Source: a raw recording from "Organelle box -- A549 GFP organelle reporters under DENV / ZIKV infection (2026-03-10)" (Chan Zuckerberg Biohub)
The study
Live A549 human lung adenocarcinoma cells, each well carrying one GFP-tagged organelle marker, were imaged in 3D every 6 h on a spinning-disk confocal in two uninfected wells, a Dengue-virus well and a Zika-virus well. The collection allows organelle markers and cell appearance to be compared across these conditions.

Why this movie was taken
It is one of 31 uninfected control fields with this marker (wells A4 and B4); this one is from B4, and no virus was added. Left: GFP-tagged SLC3A2, a plasma membrane marker, as a maximum projection that may not span the full cell depth, shown with gamma 0.7; the brightest parts can saturate. Right: label-free phase reconstructed from brightfield, one plane of the same field. Machine-predicted nucleus and membrane channels are not shown. Only 4 frames, at 0, 6, 12 and 18 h after the first; cells can move, divide or detach unseen between them. Scale 0.353 µm per pixel. Nothing was corrected for bleaching, drift or focus. Fields of one well may overlap and are not independent replicates. The field was not chosen for any event and may be uneventful.

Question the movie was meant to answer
Without virus, how do the SLC3A2 signal, cell shape, cell number and cell arrangement compare across the four time points, and what, if anything, changes?

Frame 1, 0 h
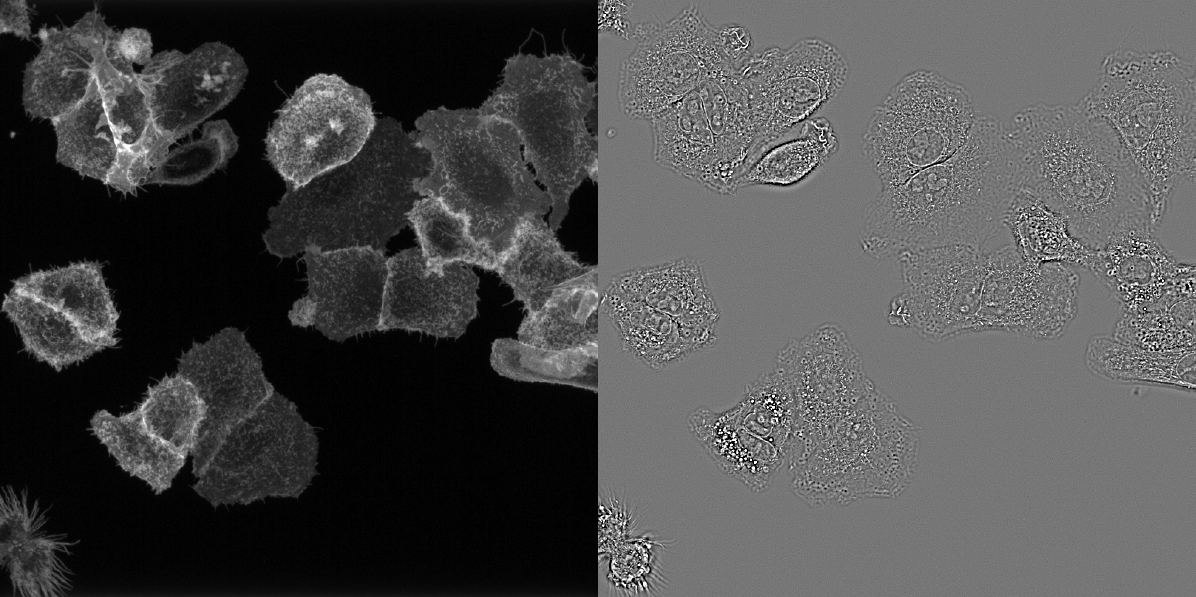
These are A549 cells, an epithelial line from a lung adenocarcinoma, growing without virus. Their tagged protein, SLC3A2 (CD98 heavy chain), is a single-pass glycoprotein. In other work it carries light chains such as LAT1 and xCT to the plasma membrane for amino acid exchange, and it also binds β-integrins, linking nutrient supply to adhesion (PMC10562705). This control asks how much the marker, cell shape and cell number change over 18 h of ordinary culture, the baseline for judging Dengue or Zika wells.

The culture is subconfluent: about 25 cells, counting those cut by the field edge, sit in islands covering a little under half the substrate, with bare ground to spread or divide into. SLC3A2 is mainly at the surface, outlining cells, marking short dorsal ridges that are probably microvilli or small folds, and filling fine protrusions at free edges. Contacts look brighter, as expected where two membranes meet and stand upright in the projection. Broad, flat cells are dim and compact ones bright; membrane stacked through greater height probably contributes, as may unequal expression. A few cells have bright central patches beside or over the nucleus, either an internal pool such as Golgi or recycling endosomes, or surface folds. The spiky form at the field's corner has two compact lobes joined by a neck and ringed by SLC3A2-positive fibres. That suits a cell late in division whose daughters have yet to respread, but retraction or two neighbours loosening together cannot be excluded from one time point.

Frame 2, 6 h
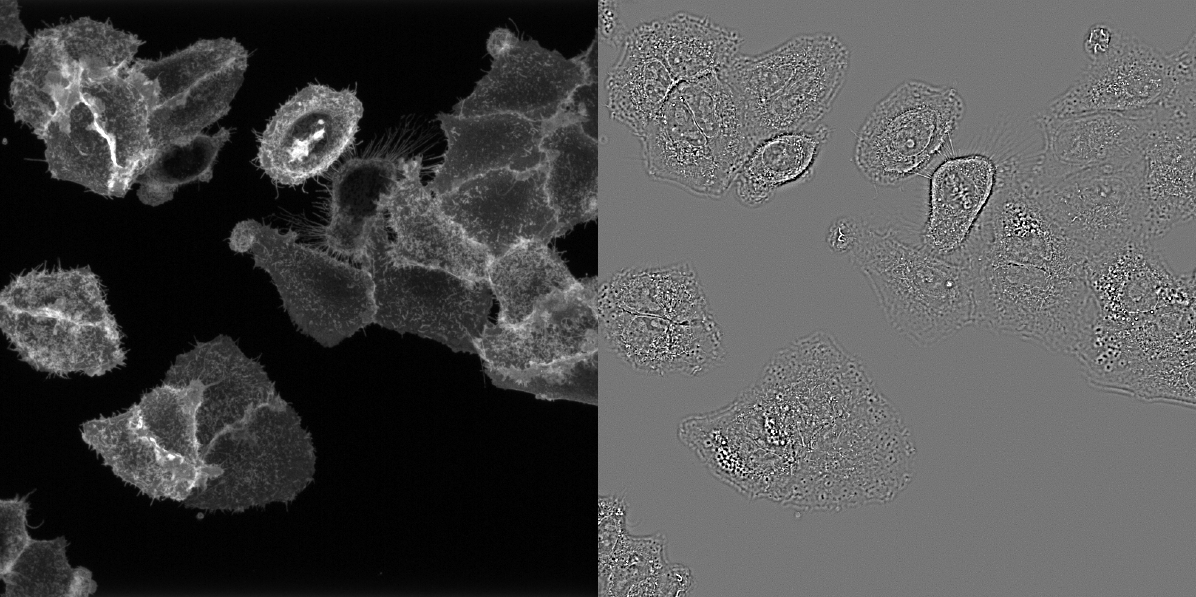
Cells are dividing in several islands over these 6 h while SLC3A2 stays at the surface. The broad, dim cell beside the bright oval one has most likely rounded for mitosis: a compact, thick-edged cell now sits near its place, anchored by long SLC3A2-positive retraction fibres. Interphase cells losing adhesion also leave such fibres (PMC10165398), but this cell shows no nuclear outline in phase, and a row of refractile clumps crosses a clear, granule-poor zone inside it, probably chromosomes on a metaphase plate. Its dark middle in the marker may be a cell top outside the projection rather than lost protein. The oval cell still has an intact nuclear outline, so it is in interphase; it now stands free, and its central patches, lying over the nucleus, are larger and brighter. Internal pool versus folded membrane remains unsettled.

Other cells have probably already divided. In the upper-left island the elongated cell with central patches is replaced, on the same ground, by two similar cells with a new SLC3A2-lined contact and a nucleus on each side, and the patches are gone. In the large island one broad cell has likewise given way to two of matching brightness. The two-lobed corner form is now two flat, touching cells, which favours division then respreading. Cells entering at the edge add to the large island, where gaps have narrowed; the left-hand pair and lower island kept their neighbours.

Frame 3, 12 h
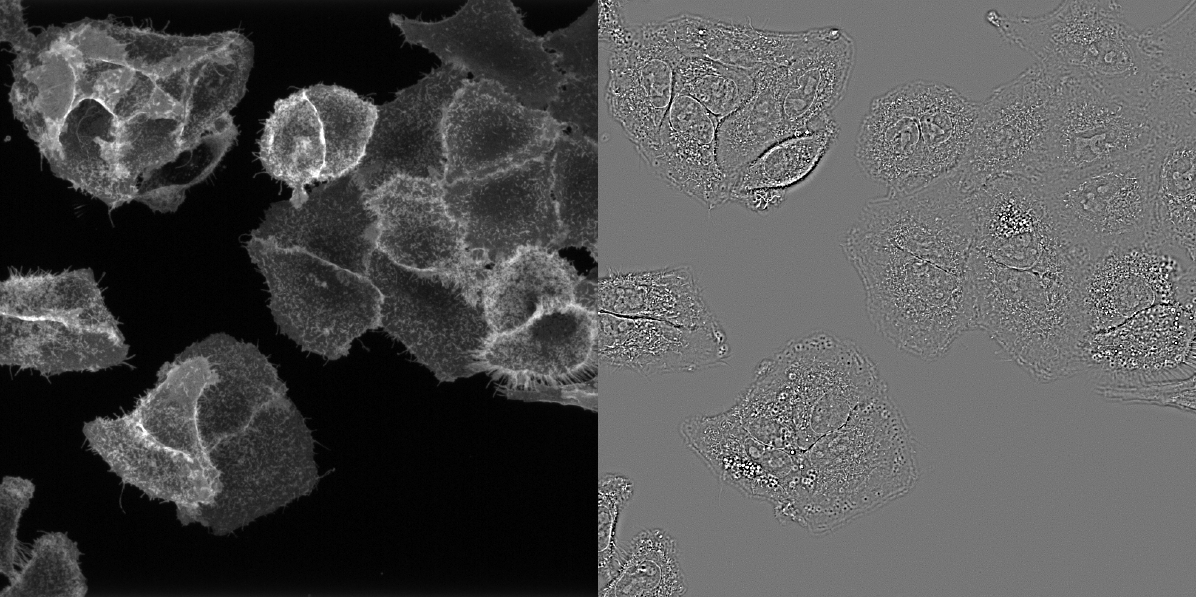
Cell division most likely accounts for the main changes here. Where the bright oval cell stood, two similarly bright cells now share a straight, SLC3A2-rich contact, with a nucleus close against each side. Together they cover about a third more ground than the mother did at 6 h, so respreading has begun. The compact cell with retraction fibres is gone, and two broad, dim cells fill its surroundings, as expected if it was in metaphase, though neither cytokinesis was captured. These dim cells match each other in SLC3A2 and are about four times dimmer than the bright pair, so bright parent gives bright pair and dim gives dim, which suggests that cells differ in expression as well as height. The oval cell's intense central patches have mostly disappeared, leaving a fainter one in one probable daughter; their identity remains open.

The upper-left island keeps about the same number of nuclei but its cells have shifted and overlap, with smooth SLC3A2-rich sheets lying across neighbours. At its edge the compact, dark-centred cell persists with a visible nucleus, a reminder that this shape alone does not mean mitosis. In the large island the bare gaps have almost closed as cells spread. One granule-filled cell at its edge goes the other way: it has drawn back along a fringe of SLC3A2-positive retraction fibres and shows no clear nucleus, so it may be entering mitosis. The left-hand pair and lower island kept their contacts, while the corner pair has partly separated, still bridged by thin fibres.

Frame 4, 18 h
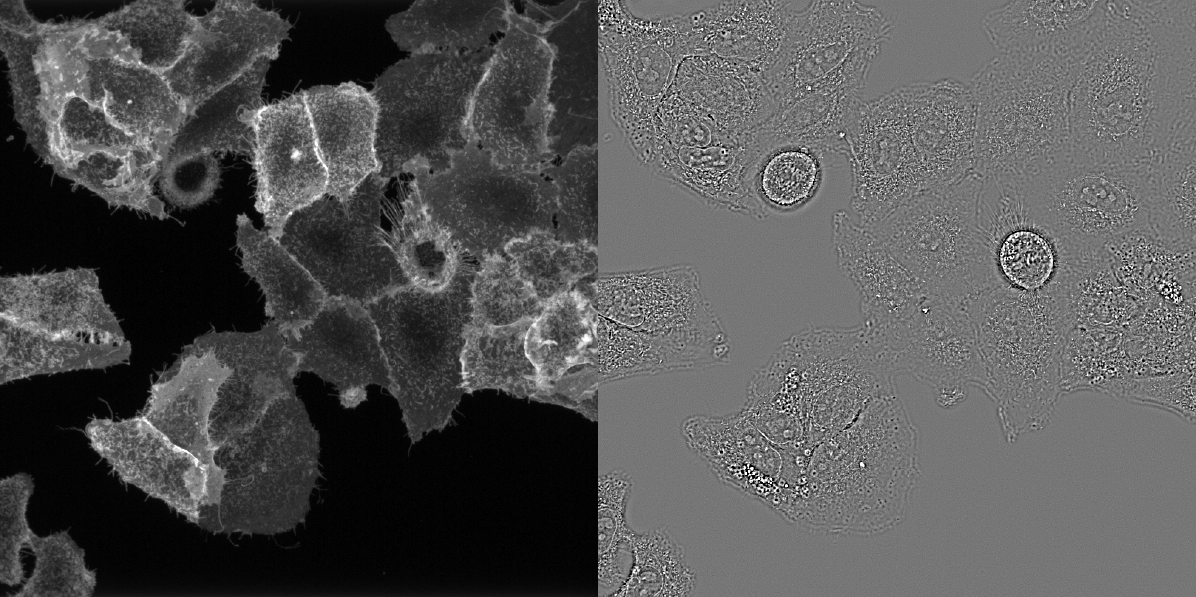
The culture is still growing and knitting together without virus, and division probably adds cells in several places. In the large island, two granular cells, one of which had drawn back on retraction fibres at 12 h, are now about four smaller granular cells. On the island's free side, one dim cell is now two of similar brightness, with nuclei on either side of a small refractile dot that could be a midbody remnant. The upper-left island also has about one more nucleus.

Two cells are now spherical in the phase image, each about 18-20 µm across, without a visible nuclear outline. The one inside the large island probably came from the textured cell there at 12 h: SLC3A2-positive retraction fibres span the ground it vacated, keeping it anchored. Mitotic rounding is the best explanation, but detachment or death cannot be excluded without resolved chromosomes. Both show SLC3A2 as rings, probably because their tops rise beyond the projection. The other sits where the compact, dark-centred cell lingered; that cell had a nucleus at 12 h, so it is probably a later rounder.

The bright probable daughters have flattened and widened, by about two fifths in area, while keeping their shared border, as expected of post-mitotic respreading; one has a small bright spot of unknown identity. The new dim pair and the spreading lower island have met, joining it to the large one, while small holes opened along the left-hand pair's contact.

Over 18 h, cells went from about 25 to about 35 and cover from under half the field to about two thirds; shapes cycled, and SLC3A2 stayed mainly at the surface, with bright and dim cells persisting and its average per covered area rising only about a tenth.

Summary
These uninfected A549 cells behave as a growing epithelial culture: they adhere, spread, make and loosen contacts, and most likely divide repeatedly, while SLC3A2 stays mainly at the plasma membrane. In other work this protein carries amino-acid transporters to the surface and binds β-integrins (PMC10562705). At 0 h, islands were separated by bare substrate, with SLC3A2 on contacts, surface ridges and fine protrusions, and a two-lobed corner form looked like a late division. By 6 h two cells, one in each of the two upper islands, had each been replaced by a matched pair on the same ground, and a broad, dim cell had contracted on SLC3A2-positive retraction fibres, with what is probably a metaphase plate in phase. By 12 h that cell and a bright oval one had each apparently been replaced by two cells of similar brightness. By 18 h the bright pair had spread wider with their border intact, further probable divisions had added cells to the large island, the lower island had joined it, and two other cells were spherical. One was still tethered by fibres, which fits mitotic rounding. Apart from the possible late division at 0 h, no cytokinesis was captured, so divisions are inferred from before-and-after shapes and nuclei.

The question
The movie answers this fairly well for one field. SLC3A2 stays mainly at the surface in all four frames, with bright and dim cells throughout. Its average per covered area rises only about a tenth, all in the first 6 h; two other uninfected fields changed by about 0 to 20%, so this is ordinary variation and there is no sign of fading. Shapes cycle between flat, compact and spherical. Cell number rises from about 25 to about 35, counted by eye with edge cells included; probable divisions occur in every interval, though entry at the edges also contributes. Cover rises from under half the field to about two thirds, and the other two fields filled in similarly. Gaps within the large island nearly vanish, islands merge by 18 h, and only a few contacts open. Six-hour gaps hide the events themselves, and one field cannot represent the wells or show any viral effect.

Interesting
1. Two cells had bright SLC3A2 patches beside or over the nucleus, and in both the patches went at probable division: the elongated upper-left cell's by 6 h, and the oval cell's, after brightening at 6 h, mostly by 12 h, leaving a fainter one in one daughter. They could be an internal pool redistributed at mitosis, or membrane folds. Confidence in the link to division is moderate, in an internal pool low; z-stacks with Golgi and endosome markers, every few minutes, would test it.

2. Bright and dim states seem to pass from parent to probable daughters. Sisters in four dim pairs differ by less than about 15%, while the bright pair is about four times brighter than the dim pair beside it. Expression may be heritable over a division, though cell height confounds this. Confidence is moderate; track lineages and measure volume-integrated GFP per cell.

3. Smooth, bright SLC3A2 sheets lie over parts of the lower and upper-left islands, small at 6 h and broad at 12 and 18 h. They may be cells or lamellae overlapping neighbours, suggesting weak contact inhibition of movement. Confidence is moderate for overlap, low for the cause; z-sections of mixed, differently labelled cells would show which membrane lies on top.

